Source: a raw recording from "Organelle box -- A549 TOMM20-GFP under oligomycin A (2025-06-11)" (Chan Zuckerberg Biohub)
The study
Live, uninfected A549 human lung adenocarcinoma cells, with TOMM20 (mitochondrial outer membrane) endogenously tagged with GFP, were given oligomycin A (0.5 or 5 µM), which blocks mitochondrial ATP synthase, or the vehicle DMSO, 3 h or 21 h before the first frame. Each of the six conditions has one well of nine fields; fields may overlap and are not independent replicates.

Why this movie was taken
It is one field of well 06, given 5 µM oligomycin A 3 h before the first frame; the comparable vehicle well is 04. It was not chosen for what it shows. Top left: TOMM20-GFP. Top right: brightfield, one plane. Bottom left: nuclear stain. Bottom right: merge, GFP green, nuclei magenta. Three frames only, at 3, 4 and 5 h after treatment; cells can move, divide or detach unseen between them. Spinning-disk confocal, 0.349 µm per pixel. GFP is a maximum projection that may not span the full cell depth. Fluorescence is reduced in size and shown at gamma 0.7 with fixed contrast; the brightest parts can saturate. Bleaching, drift and focus are uncorrected.

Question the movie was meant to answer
Do the distribution and brightness of TOMM20-GFP, the nuclei or the cell shapes change between 3 and 5 h in 5 µM oligomycin A, and if so, how?

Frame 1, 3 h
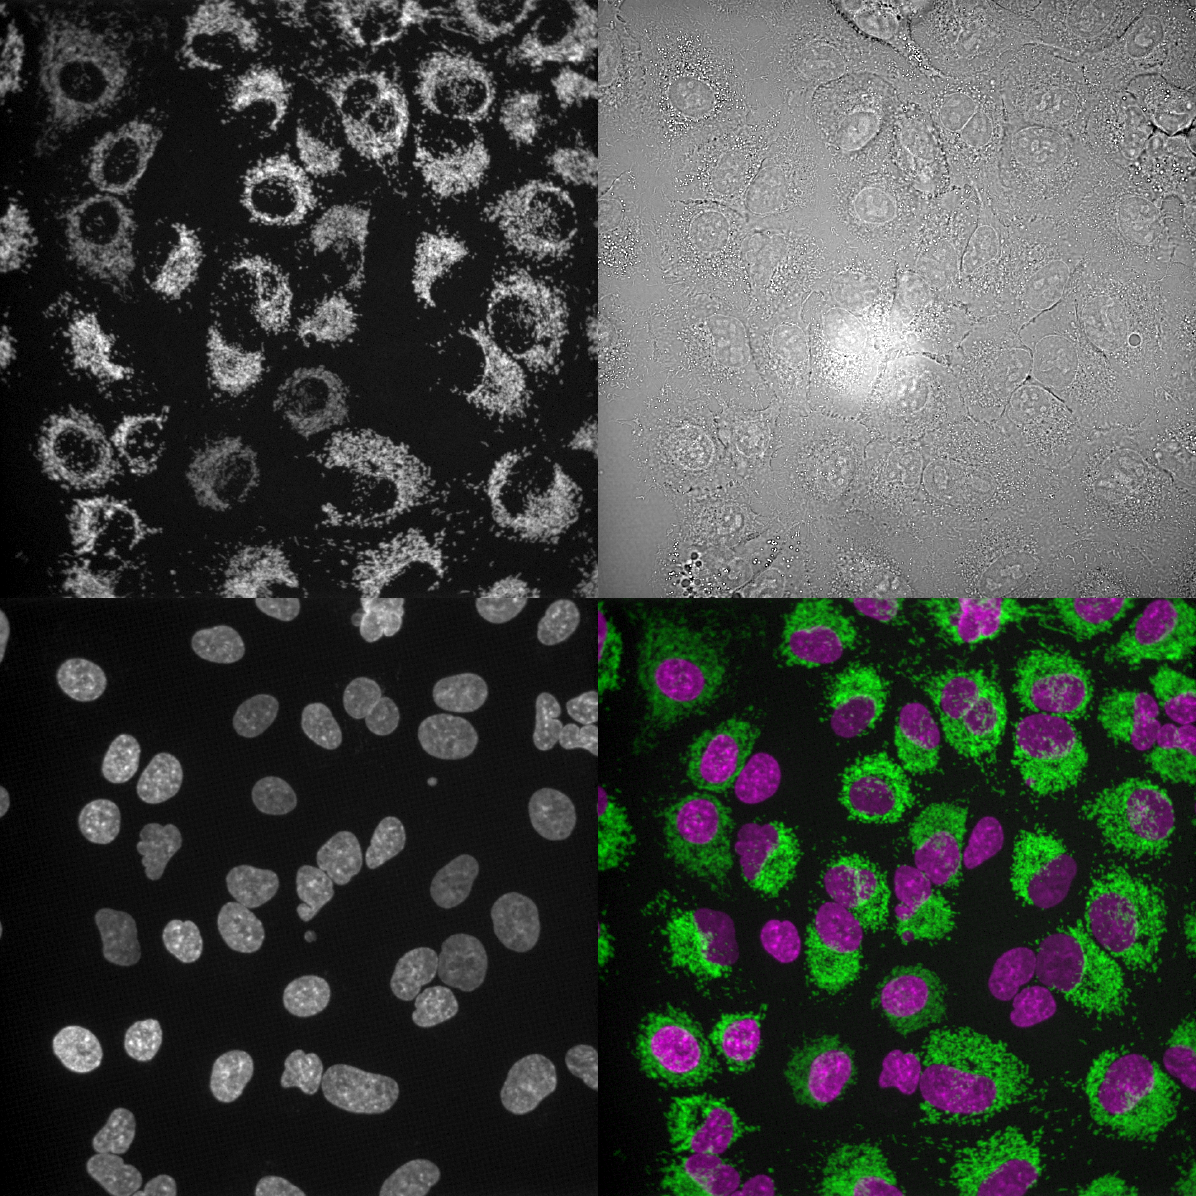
These A549 cells carry GFP on TOMM20, an import receptor of the outer membrane, so the signal maps where mitochondria lie and how much tagged receptor they carry, not their membrane potential or ATP output. Normally, respiration pumps protons out of the matrix and ATP synthase lets them back to make ATP, while fusion, fission and microtubule transport shape the network. Oligomycin blocks the synthase's proton channel, so cells must lean on glycolysis, which lung cancer cells can raise when respiration is blocked (PMC9179427). In another epithelial line, oligomycin triggered cleavage of the fusion protein OPA1, but only in cells made dependent on respiration (PMC4021475), so that route to fragmentation is possible here, not certain.

At 3 h, the mitochondria are mostly short rods and grains, though the large dim cell keeps some finer threads. A field of the vehicle well at the same hour has long, branching tubules, and a field at 0.5 µM is still largely tubular, while two other 5 µM fields of this well are granular too. Fragmentation therefore goes with 5 µM oligomycin, with one well per condition. The rings and one-sided crescents around nuclei also occur in vehicle, where a similar share of TOMM20 lies more than 5 µm from the nucleus (about 0.3), so the perinuclear placement is not a drug sign. TOMM20 brightness varies between cells, and several nuclei have almost no GFP around them, probably because those cells are untagged or express little.

Most cells remain flat and attached, with granular cytoplasm and visible nucleoli. Most nuclei are smooth ovals, though some are lobed, and a few tiny stained bodies could be micronuclei or debris. Widespread death is not evident.

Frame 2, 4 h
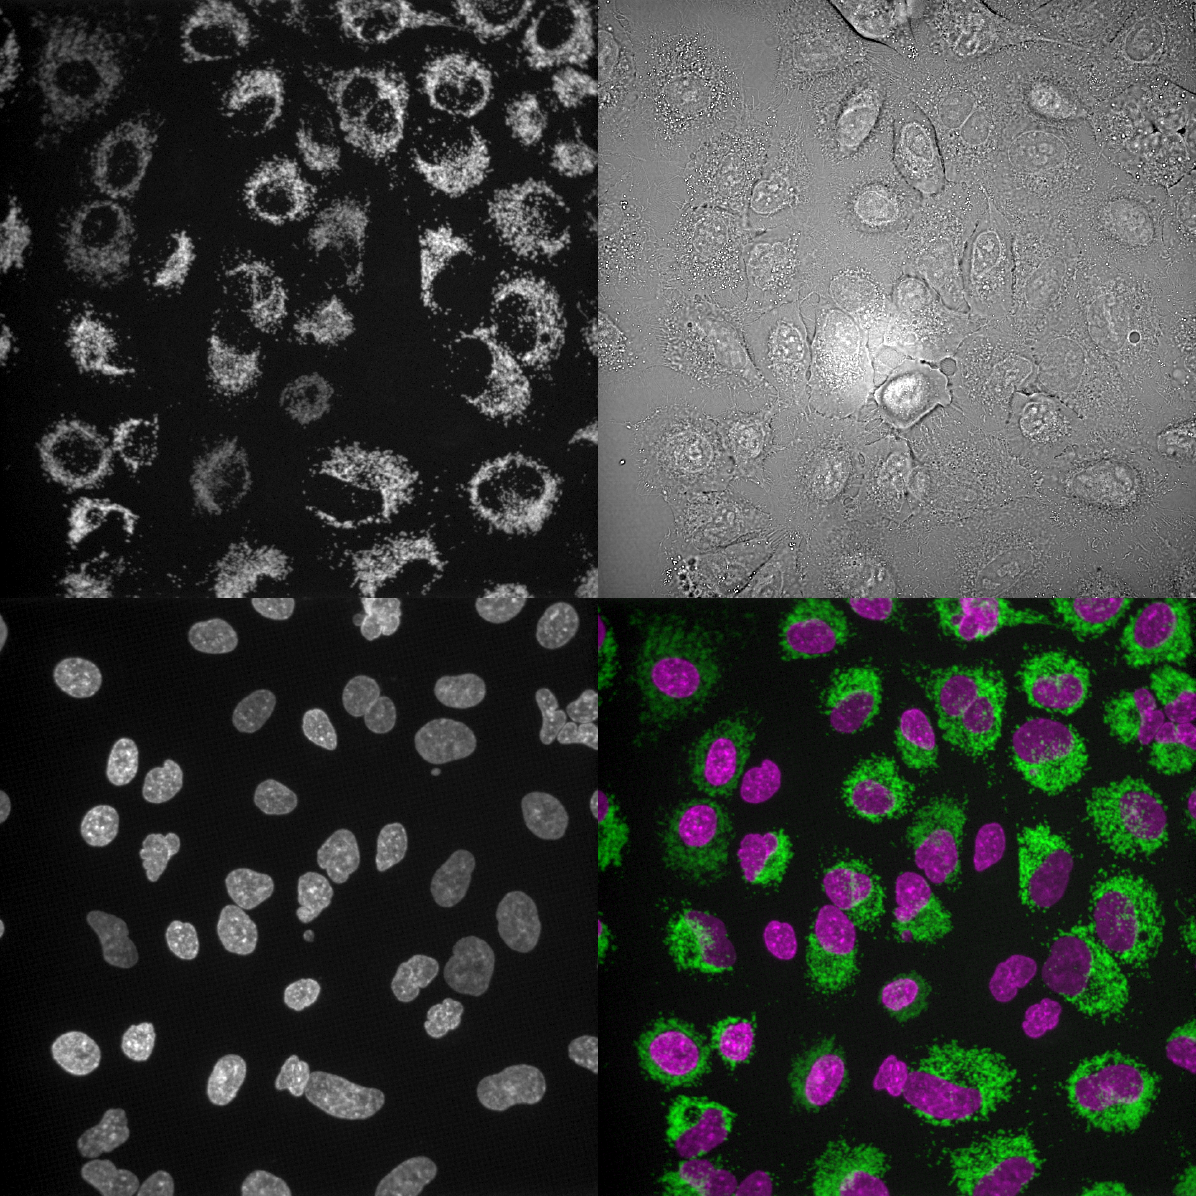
Some cells are pulling in their margins, and their mitochondria are drawing closer to the nucleus. The clearest is a dim-TOMM20 cell near the centre: flat at 3 h, it now stands up with sharp edges, thin retraction fibres and a rounded bleb, while its mitochondrial patch covers less area and its nucleus has gone from about 206 to 125 µm². Milder nuclear shrinkage is general, including in cells without GFP: 26 of 33 followed nuclei cover over 5% less area, with a median loss near 10%, and some are more indented. In a vehicle field the median did not change in this hour, and at 0.5 µM it hardly moved. A less-spread cell flattens its nucleus less, so this need not mean chromatin condensation; I see no nuclear fragmentation typical of apoptosis.

Elsewhere, the rings and crescents persist, but with fewer outlying mitochondria and weaker TOMM20 signal. The signal summed around each nucleus falls by about a quarter, and it does so equally in vehicle, so the dimming is no evidence of receptor loss or mitophagy; bleaching, focus or shape could produce it. ATP shortage weakening adhesion and ion balance is a possible cause of retraction, and the steadier vehicle nuclei favour a drug contribution, but one well per condition cannot exclude a well effect or light stress. Most cells remain attached, so the response is uneven.

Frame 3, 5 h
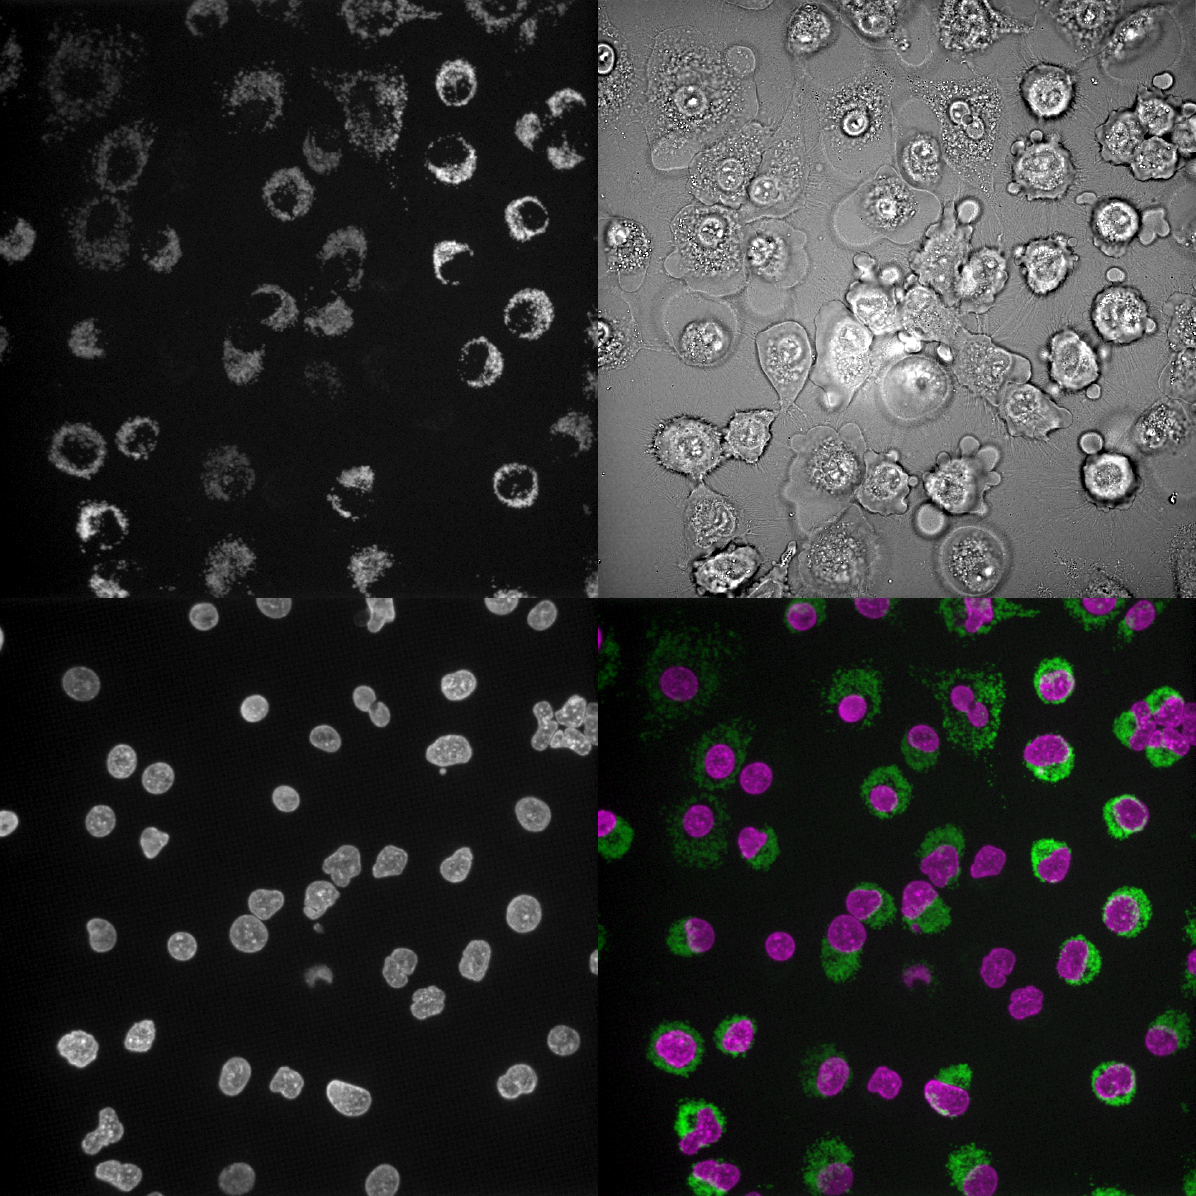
Between 4 and 5 h, injury spreads to nearly every cell, in two forms. Mostly on one side of the field, with a smaller group in the opposite lower corner, cells contract into rough, often blebbing bodies on retraction fibres. Their mitochondria pack into tight TOMM20 collars: the share lying more than 5 µm from the nucleus drops from about a quarter to a twentieth. The brightest parts stay about as bright, though the signal summed per cell halves. Others, mostly across the field, keep a granular centre but push out broad, clear membrane balloons. Their mitochondria stay scattered, both peak and summed TOMM20 signal halve, and their nuclei become small (median near 90 µm²), round and somewhat smoother, with stark nucleoli. The cell that retracted first is now a swollen disc with a faint, smeared nucleus and almost no GFP, so it has probably lysed.

A vehicle field also changes in this hour: part of its cells contract onto retraction fibres, nuclei lose about a quarter of their area, and summed TOMM20 falls by about 40%. Contraction and dimming are therefore not specific to oligomycin. Large balloons are: they fill two other 5 µM fields of this well but are missing from the vehicle and 0.5 µM fields. Ballooning without nuclear fragmentation suggests oncotic injury, in which too little ATP lets sodium and water in and membrane lifts off the cortex (PMC3513597). The fit is partial, because oncosis elsewhere swells nuclei too (PMC11322923) and these shrink. A shared stress, such as light or culture conditions, probably adds to the drug. Neither ATP nor membrane permeability was measured.

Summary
A549 mitochondria normally make ATP by letting protons re-enter the matrix through ATP synthase; oligomycin blocks that route, leaving glycolysis to power ion pumps, adhesion and the actin cortex. At 3 h, most cells were flat and attached, with short, granular mitochondria in rings or crescents around nuclei; a vehicle field had the same perinuclear placement but long tubules. By 4 h, some cells had retracted, most clearly a dim-TOMM20 cell near the centre, and most nuclei covered slightly less area. By 5 h, nearly every cell was injured. Many had contracted, often with blebs, and wore tight mitochondrial collars. Many others had clear membrane balloons, dim, scattered TOMM20 and small, round nuclei. The central cell had become a swollen disc with a faint nuclear remnant and almost no GFP, so it had probably lysed. Vehicle cells also contracted and dimmed by 5 h, but without balloons. Energy failure with loss of volume control, an oncotic injury, is a plausible explanation for the balloons, but ATP, ion balance and membrane permeability were not measured.

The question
Yes, all three changed, slightly from 3 to 4 h and strongly from 4 to 5 h. TOMM20-GFP drew tightly around nuclei in contracting cells, where its brightest parts dimmed least, and dimmed in place in ballooning cells; the signal summed around each nucleus fell to about 0.36 of its 3 h value. Median nuclear area fell from about 215 to 117 µm², and ballooned cells' nuclei became round, without clear apoptotic fragmentation. Cells went from flat to retracted, blebbing or ballooned. In a vehicle field summed TOMM20 fell to about 0.44 and nuclear area to 0.75, with partial contraction, so much of the dimming and some of the shrinkage are not specific to the drug. Fragmentation already present at 3 h, stronger nuclear shrinkage and ballooning set the 5 µM fields apart. A 0.5 µM field changed less than vehicle, so well, light or culture effects matter too. With one well per condition and no pre-drug frame, the cause stays only partly answered; cell thickness, focus and bleaching prevent reading GFP brightness as protein amount.

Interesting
1. Contracted and ballooned cells occupy largely different regions of this field, but they are intermixed in two other fields of the well, so the sides are probably local chance or conditions. The two forms could be successive stages or separate outcomes. The central cell retracted before it swelled, which favours stages in at least one case. Frames every few minutes, a membrane-impermeant dye and unilluminated fields would help.

2. Perinuclear gathering belongs to contraction, not to injury as such: contracted cells lost nearly all TOMM20 lying more than 5 µm from the nucleus, while ballooned cells, including the large dim one in the upper left corner, kept theirs scattered at 5 h. Much of the gathering may therefore be passive packing rather than motor transport. I am moderately confident; 3D imaging with cell outlines, and dynein or myosin inhibition, would test it.

3. Nuclei in ballooned cells become round and lose about half their projected area, whereas nuclei in contracted cells shrink about as much but keep their outline and speckle. Lost cytoskeletal tension or altered ions could relax the nucleus, though classic oncosis would swell it. The shape change is clear, the texture difference small, since focus affects it. Nuclear z-stacks, a histone reporter and osmotic or actin perturbation could separate these.

